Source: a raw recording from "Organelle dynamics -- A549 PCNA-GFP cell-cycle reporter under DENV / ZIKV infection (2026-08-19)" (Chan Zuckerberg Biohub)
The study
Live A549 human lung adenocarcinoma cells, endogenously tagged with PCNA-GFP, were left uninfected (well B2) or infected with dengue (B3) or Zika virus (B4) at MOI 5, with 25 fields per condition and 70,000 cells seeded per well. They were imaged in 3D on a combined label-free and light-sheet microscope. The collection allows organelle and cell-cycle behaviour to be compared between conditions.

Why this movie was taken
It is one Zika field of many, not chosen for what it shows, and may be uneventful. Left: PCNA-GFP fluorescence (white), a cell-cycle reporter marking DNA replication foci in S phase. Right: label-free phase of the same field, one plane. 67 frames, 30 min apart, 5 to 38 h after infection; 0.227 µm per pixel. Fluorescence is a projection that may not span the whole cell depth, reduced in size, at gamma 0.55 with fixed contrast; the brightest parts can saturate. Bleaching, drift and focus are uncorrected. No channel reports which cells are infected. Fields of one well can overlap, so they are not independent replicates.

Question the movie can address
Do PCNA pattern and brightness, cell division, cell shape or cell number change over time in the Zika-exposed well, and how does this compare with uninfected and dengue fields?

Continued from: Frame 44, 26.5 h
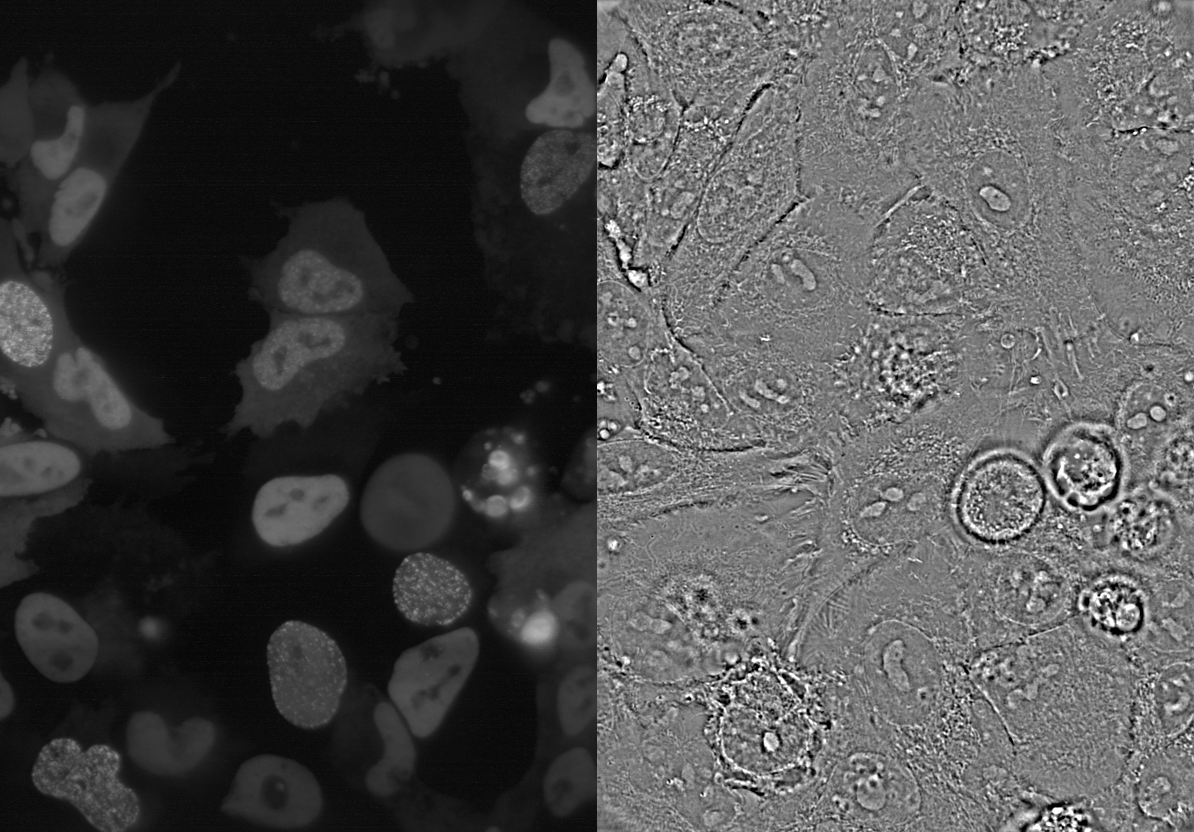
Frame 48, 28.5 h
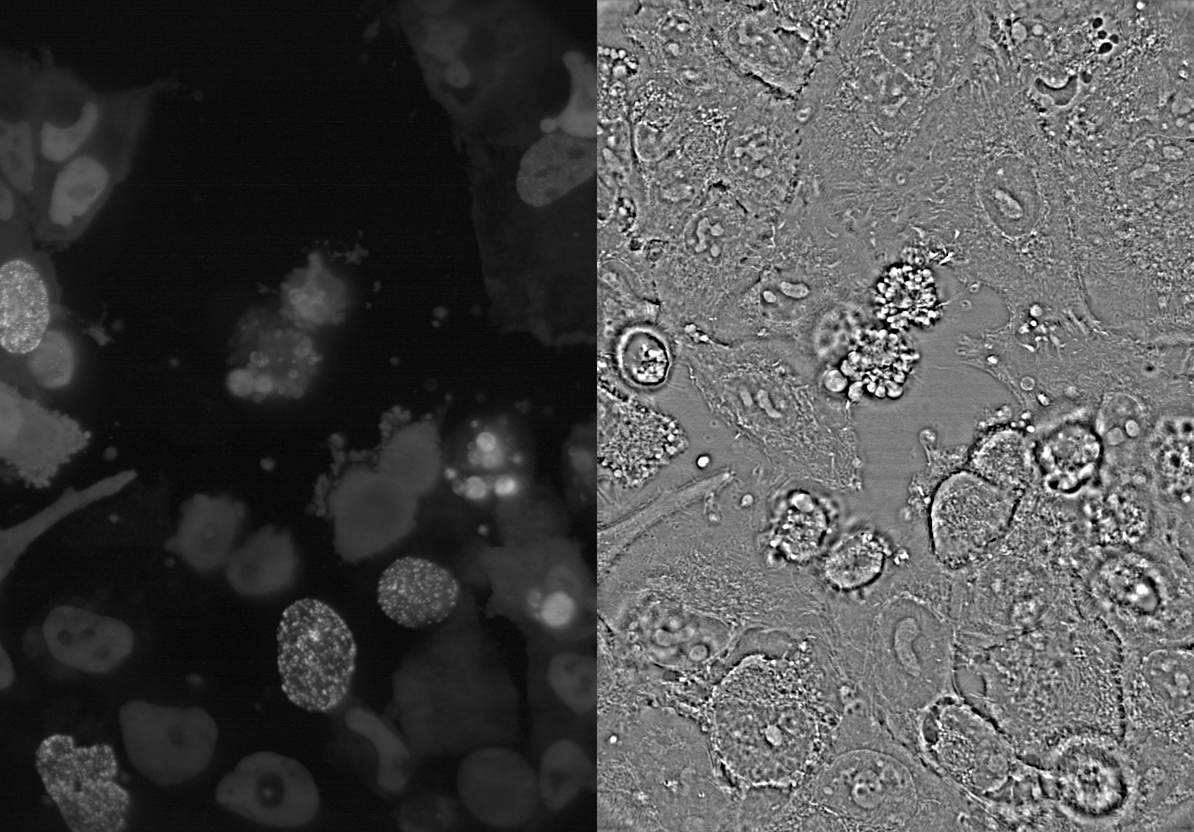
Mitosis and death both surge. The remaining bright cell breaks down its nuclear envelope by 27.0 h, is a smooth sphere at 27.5–28.0 h and forms two blebbing daughters by 28.5 h. Its partner splits by 28.0 h and the daughters are respreading, so the two cells that left S together divide only about 30 min apart. Two PCNA-poor cells at upper left round by 27.0 h and probably divide by 27.5–28.0 h. The wedge-shaped nucleus, which lost its foci with this group at about 24 h, loses its boundary only by 28.5 h, probably entering mitosis after a G2 of about 4.5 h.

The two central nuclei die in succession. The upper is intact at 27.5 h but collapsed under blebs at 28.0 h; the lower follows by 28.5 h, both with PCNA in fragments, consistent with apoptosis. Having loaded foci at 24.5 and 20.5 h and kept them, they probably died during S, which reopens replication stress as an explanation. The notched upper-left cell, whose foci lasted only from 20.5 to about 22.5 h, also collapses by 27.0 h. No death can be assigned to Zika.

The large oval nucleus has bright foci again by 27.0 h and they strengthen to 28.5 h, so its pale frame was transient and S phase continues.

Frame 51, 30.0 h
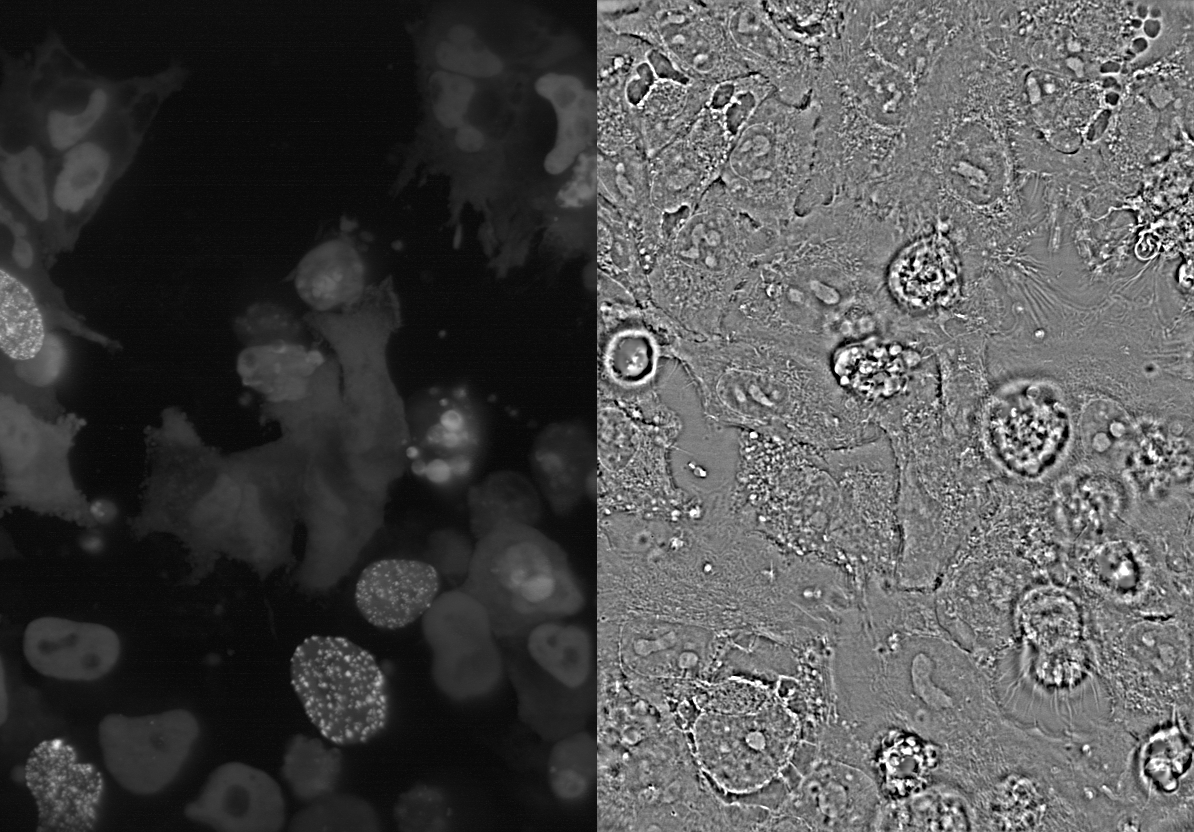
The wedge-shaped cell proves to be in mitosis. By 29.0 h it has rounded, with a dark band across its diffuse PCNA that probably marks aligned chromosomes. It is a sphere at 29.5 h and pinched at the waist by 30.0 h, so anaphase and cleavage followed within about 1 h. Both daughter pairs of the synchronous bright cells respread and flatten. Their PCNA remains largely cytoplasmic, with faint nuclear outlines emerging, consistent with early nuclear re-import.

Death continues too. The focus-bearing nucleus in the upper-right flat cell is lost by 29.0 h as its cytoplasm retracts, leaving fibres and a blebbing mass at the field edge; apoptosis fits best. The two central victims lose their blebs and compact. The curved nucleus and the nearby sphere give way by 29.5 h to blebbing, PCNA-poor bodies, so division and death cannot be separated there.

The large oval nucleus resolves into fewer, coarser foci, consistent with progress through S. Zika's role remains unknown.

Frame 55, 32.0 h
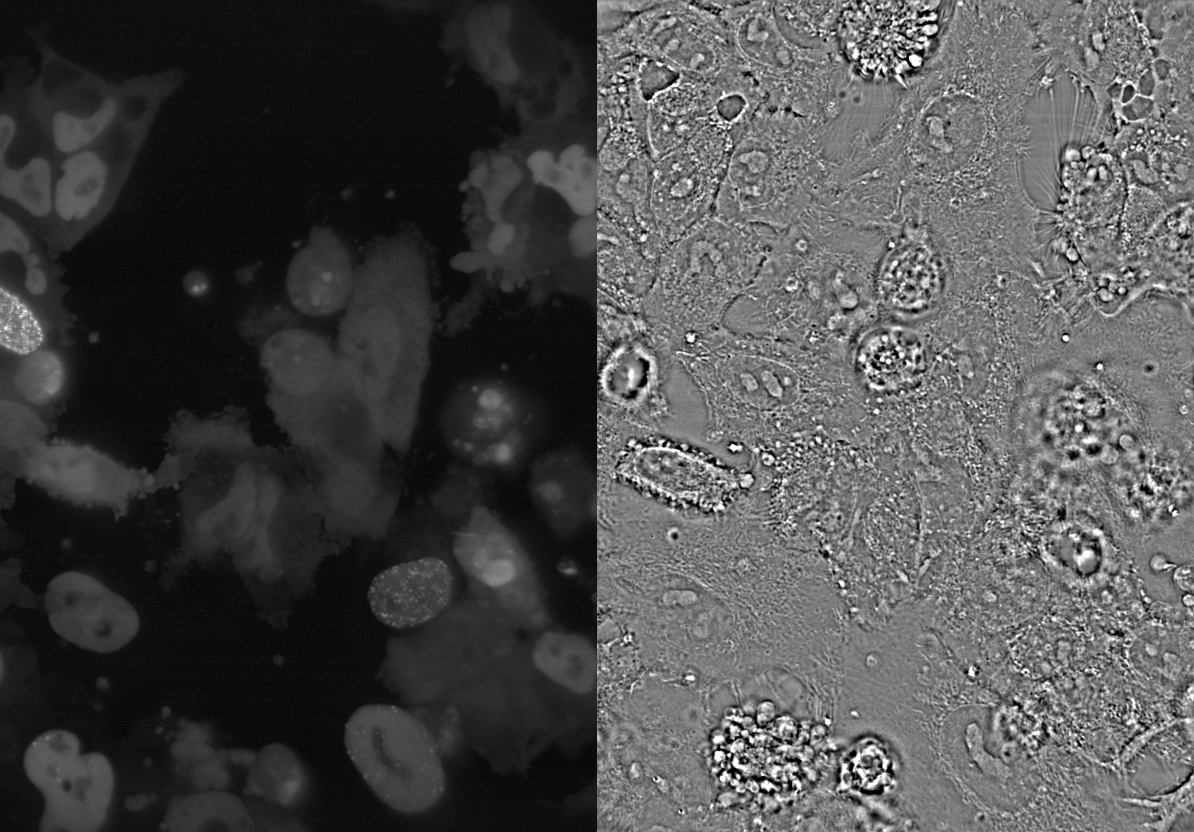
Two nuclei finish S phase while another cell dies suddenly. The large oval nucleus still has dense foci at 30.0 h, loses most of them by 30.5–31.0 h and by 32.0 h is almost smooth around a dark nucleolus. It is the nucleus that first loaded clamps at 15.0–15.5 h, which makes that event S entry and this S phase about 16 h long; one uninfected nucleus in the same experiment took nearly 20 h, so the length need not reflect infection. The lobed lower-left nucleus follows about an hour later, keeping coarse foci to 31.0 h and only a few dots by 32.0 h. The round nucleus above keeps its foci throughout.

Between them, the cell that had contracted to a ragged granular rim keeps an intact, smooth nucleus through 31.5 h, but by 32.0 h it is a coarsely blebbing mass with only faint PCNA fragments. This fits apoptosis. It had finished S by 22.0 h and never divided, so it probably died after some 10 h in G2; the deaths are not confined to replicating cells. A PCNA-poor blebbing mass also appears at the top edge by 31.5 h, and the upper-right cell retracts on fibres by 32.0 h; their fates are unresolved.

The wedge-shaped cell's products flatten by 30.5 h, completing rapid mitotic exit. The synchronous cells' daughters show clearer nuclei but little PCNA enrichment, so nuclear recovery is slow. Zika's role remains unknown.

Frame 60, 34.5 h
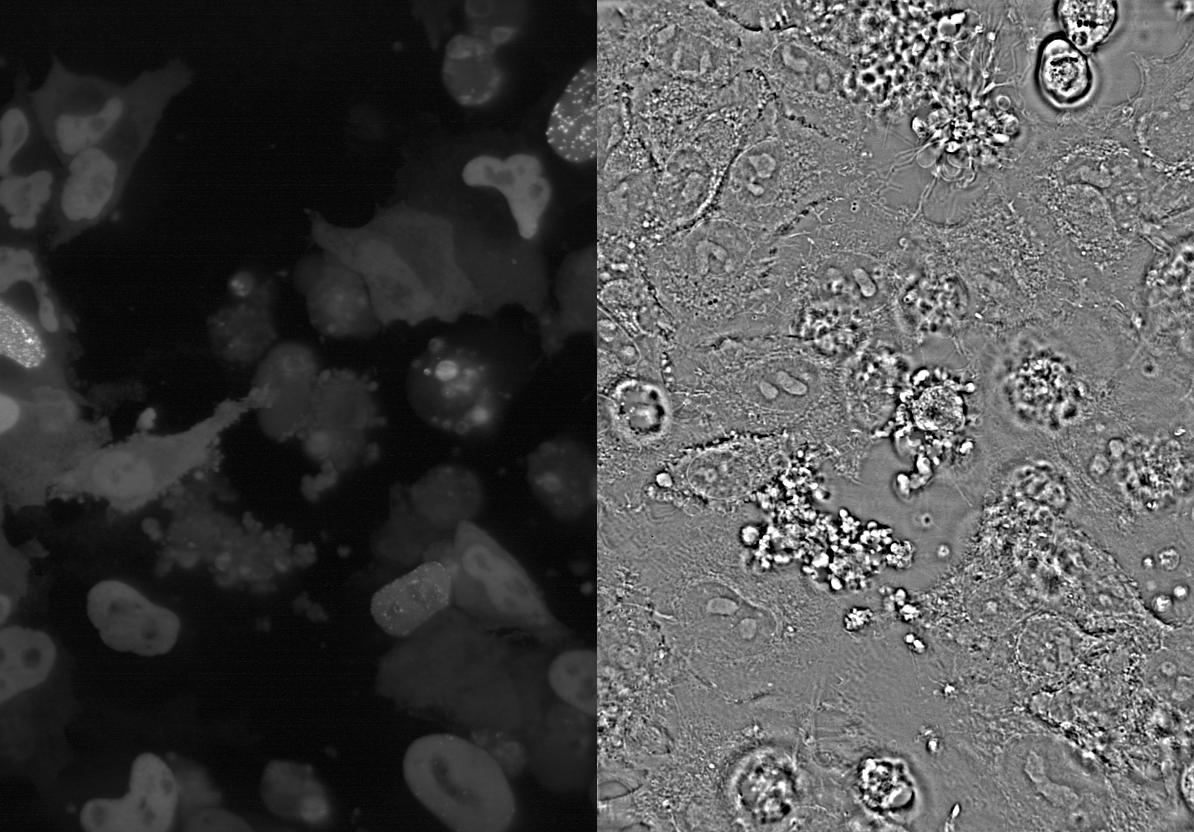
Death now reaches cells that had recently divided. The low central flat cell or pair, with faint nuclei, begins blebbing along its lower edge at 34.0 h and is wholly fragmented by 34.5 h; the flat cell beside it goes from spread to blebbing within that last 30 min. Both are probably daughters of the synchronous bright cells, about 6 h after division, and had never concentrated PCNA well in their nuclei. Apoptosis in early G1 fits, and the slow nuclear recovery may have been an early sign of damage rather than mere delay. A third likely daughter instead moves upward and stays spread.

The upper-right cell collapses by 32.5 h and becomes two smooth, refractile bodies, probably swelling after death, though division is not excluded. A PCNA-poor neighbour at the top blebs from 33.5 h without recovering. The retracted left cell respreads and extends a long process, so retraction is not always terminal.

The large oval nucleus sheds its last foci, while the round one keeps fewer. No division is clear; Zika's role remains unknown.

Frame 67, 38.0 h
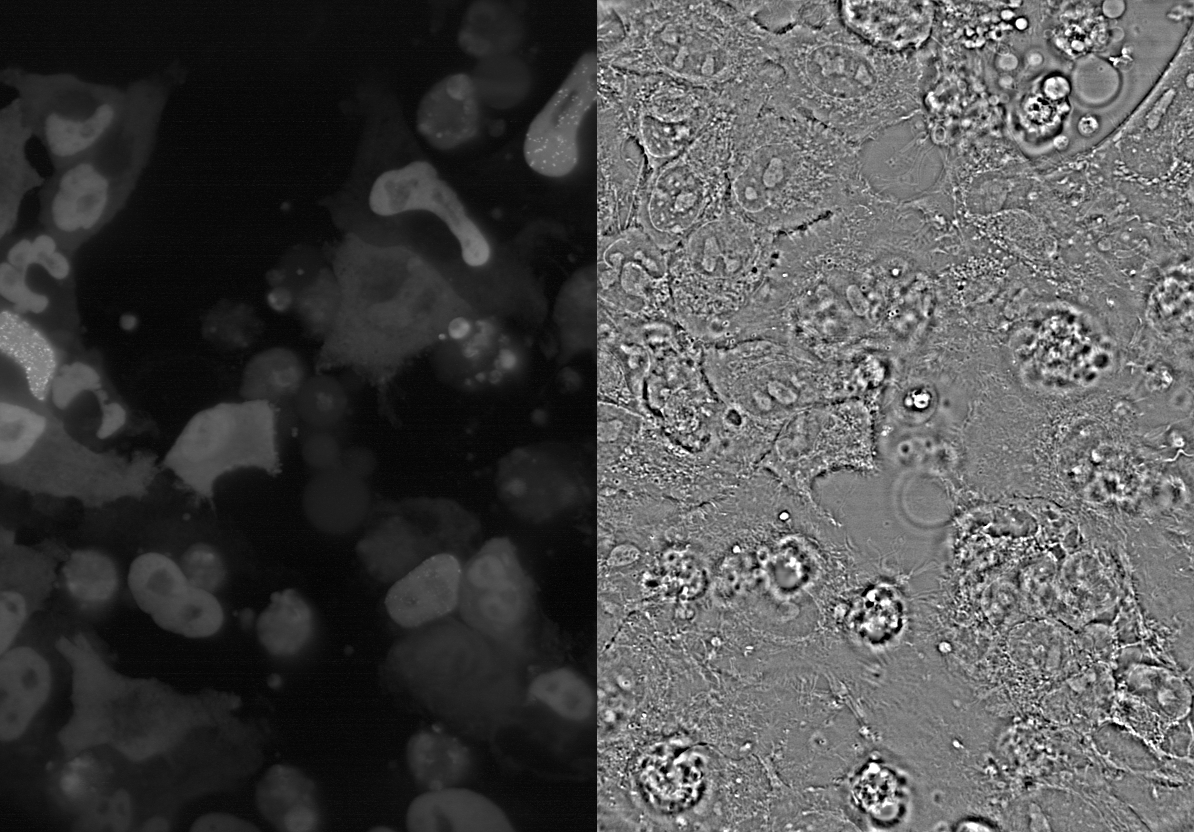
Dead cells now swell and leak while survivors still replicate and divide. The low fragmented mass separates into two compact bodies by 35.0 h, supporting two dying cells. The neighbouring blebbing cell smooths into a refractile ovoid by 35.5 h, then only dim, balloon-like remnants are left from 36.5 h. This fits late membrane failure after apoptosis (secondary necrosis).

The lobed lower-left cell, whose S phase ended near 32 h, rounds into a smooth sphere at 35.0 h and is already blebbing and respreading with diffuse PCNA at 35.5 h, fitting mitosis and rapid exit; a dim nucleus that appears beside it by 36.0–36.5 h could belong to a sister. The round nucleus loses nearly all foci by 38.0 h, while the large oval one remains intact hours after S. A nucleus at the upper-right edge and one at the left edge still carry foci at 38 h.

The third likely daughter of the synchronous pair stays spread with little nuclear PCNA enrichment about 10 h after division, so slow nuclear recovery alone does not predict death, weakening my earlier suggestion. The long-process cell retracts but keeps its nucleus. Three uninfected fields sampled to 38 h show no comparable collapse, while a dengue field does, so infection is a likely contributor, but no single death can be assigned to it.

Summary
PCNA-GFP follows each A549 cell's replication: clamps gather into foci in S phase, are released as replication ends, and spread through the cell when the nuclear envelope breaks down. Zika replicates in the cytoplasm, so any effect on this cycle would be indirect. From 5 to about 19 h the population stays asynchronous and mostly intact, with nuclei starting and finishing S and cells dividing repeatedly (about 10–11, 12, 17.5–19 h). One rounded cell fails to recover and bursts by 17 h. From 19 h, cells collapse within 30 min into blebs and PCNA fragments, consistent with apoptosis; the first are two adjoining S-phase nuclei, and at 22 h the cell curved around the burst sphere's remains follows. Division and death then run side by side: a group that left S together at 23.5–24 h divides mainly at 26–28.5 h, while the two central cells die at 28–28.5 h and probable G1 daughters at 34.5 h. By 38 h many refractile, granular or ballooned remains lie among survivors and few nuclei hold foci. Some remains had swollen and lost PCNA, fitting secondary necrosis.

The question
Largely yes, for these fields. Cell shape changes most. The area of strong phase texture, produced mainly by rounded, blebbing and dead cells, is about 2% of this field to 24 h and 9–10% after 32 h. A second Zika field rises from about 3% to 18% and a dengue field from about 3% to 6–8%. Three uninfected fields never exceed 4%, and their brief peaks coincide with mitoses; sampled frames show no collapsing cells. Infection therefore probably raises death, but each condition is one well, uninfected fields start sparser, and no single cell is known to be infected. PCNA pattern discriminates less: focal nuclei fall from about 6–8 to 1 here, but also wane in uninfected fields as groups of cells leave S, then recover in one of them. Brightness falls in all conditions, so bleaching and cycle stage confound it. Mitoses continue to at least 28–30 h, with one probable at 35 h, so there is no general arrest. Net cell number was not measured.

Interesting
1. Cells die from different cycle states: with foci (19, 22, 23.5, 28–28.5 h), with a smooth nucleus about 10 h after S without dividing (32 h) and probably in G1 (34.5 h). This could mean death follows accumulated infection or stress more than a replication fault. In other work A549 apoptosis from Zika appears mostly around 48 h (PMC8835863), so deaths from 19 h are early; high viral dose or imaging stress on infected cells could contribute. Fairly sure of the pattern, unsure of the cause. Test with tracked cells, a viral antigen or RNA reporter, caspase sensor and γH2AX, across all three wells.

2. Indented or curved nuclei are prominent at 21.5, 26.5 and 38 h. In other work Zika replication vesicles cluster on one side of the nucleus in about 80% of infected A549 cells by 24 h (PMC13288479), which might dent it. But the most notched nucleus here was pressed by a dying cell, and uninfected nuclei can also be crescent-shaped after division. Low confidence in a viral origin. Test by staining NS3 or double-stranded RNA and scoring nuclear shape blind.

3. Cell-cycle timing looks largely ordinary until cells die. Envelope breakdown follows the last foci by about 1–4.5 h here and 2–4 h in three uninfected cells; one S phase lasts about 16 h here and one nearly 20 h uninfected. Post-mitotic PCNA differs more: several uninfected daughters regain nuclear signal within about 1 h, whereas some daughters here had not by 6–10 h. Low expression, poor import or early damage could explain this. Moderately sure of the contrast from few cells. Test with CDK2 and nuclear-import reporters in all wells.

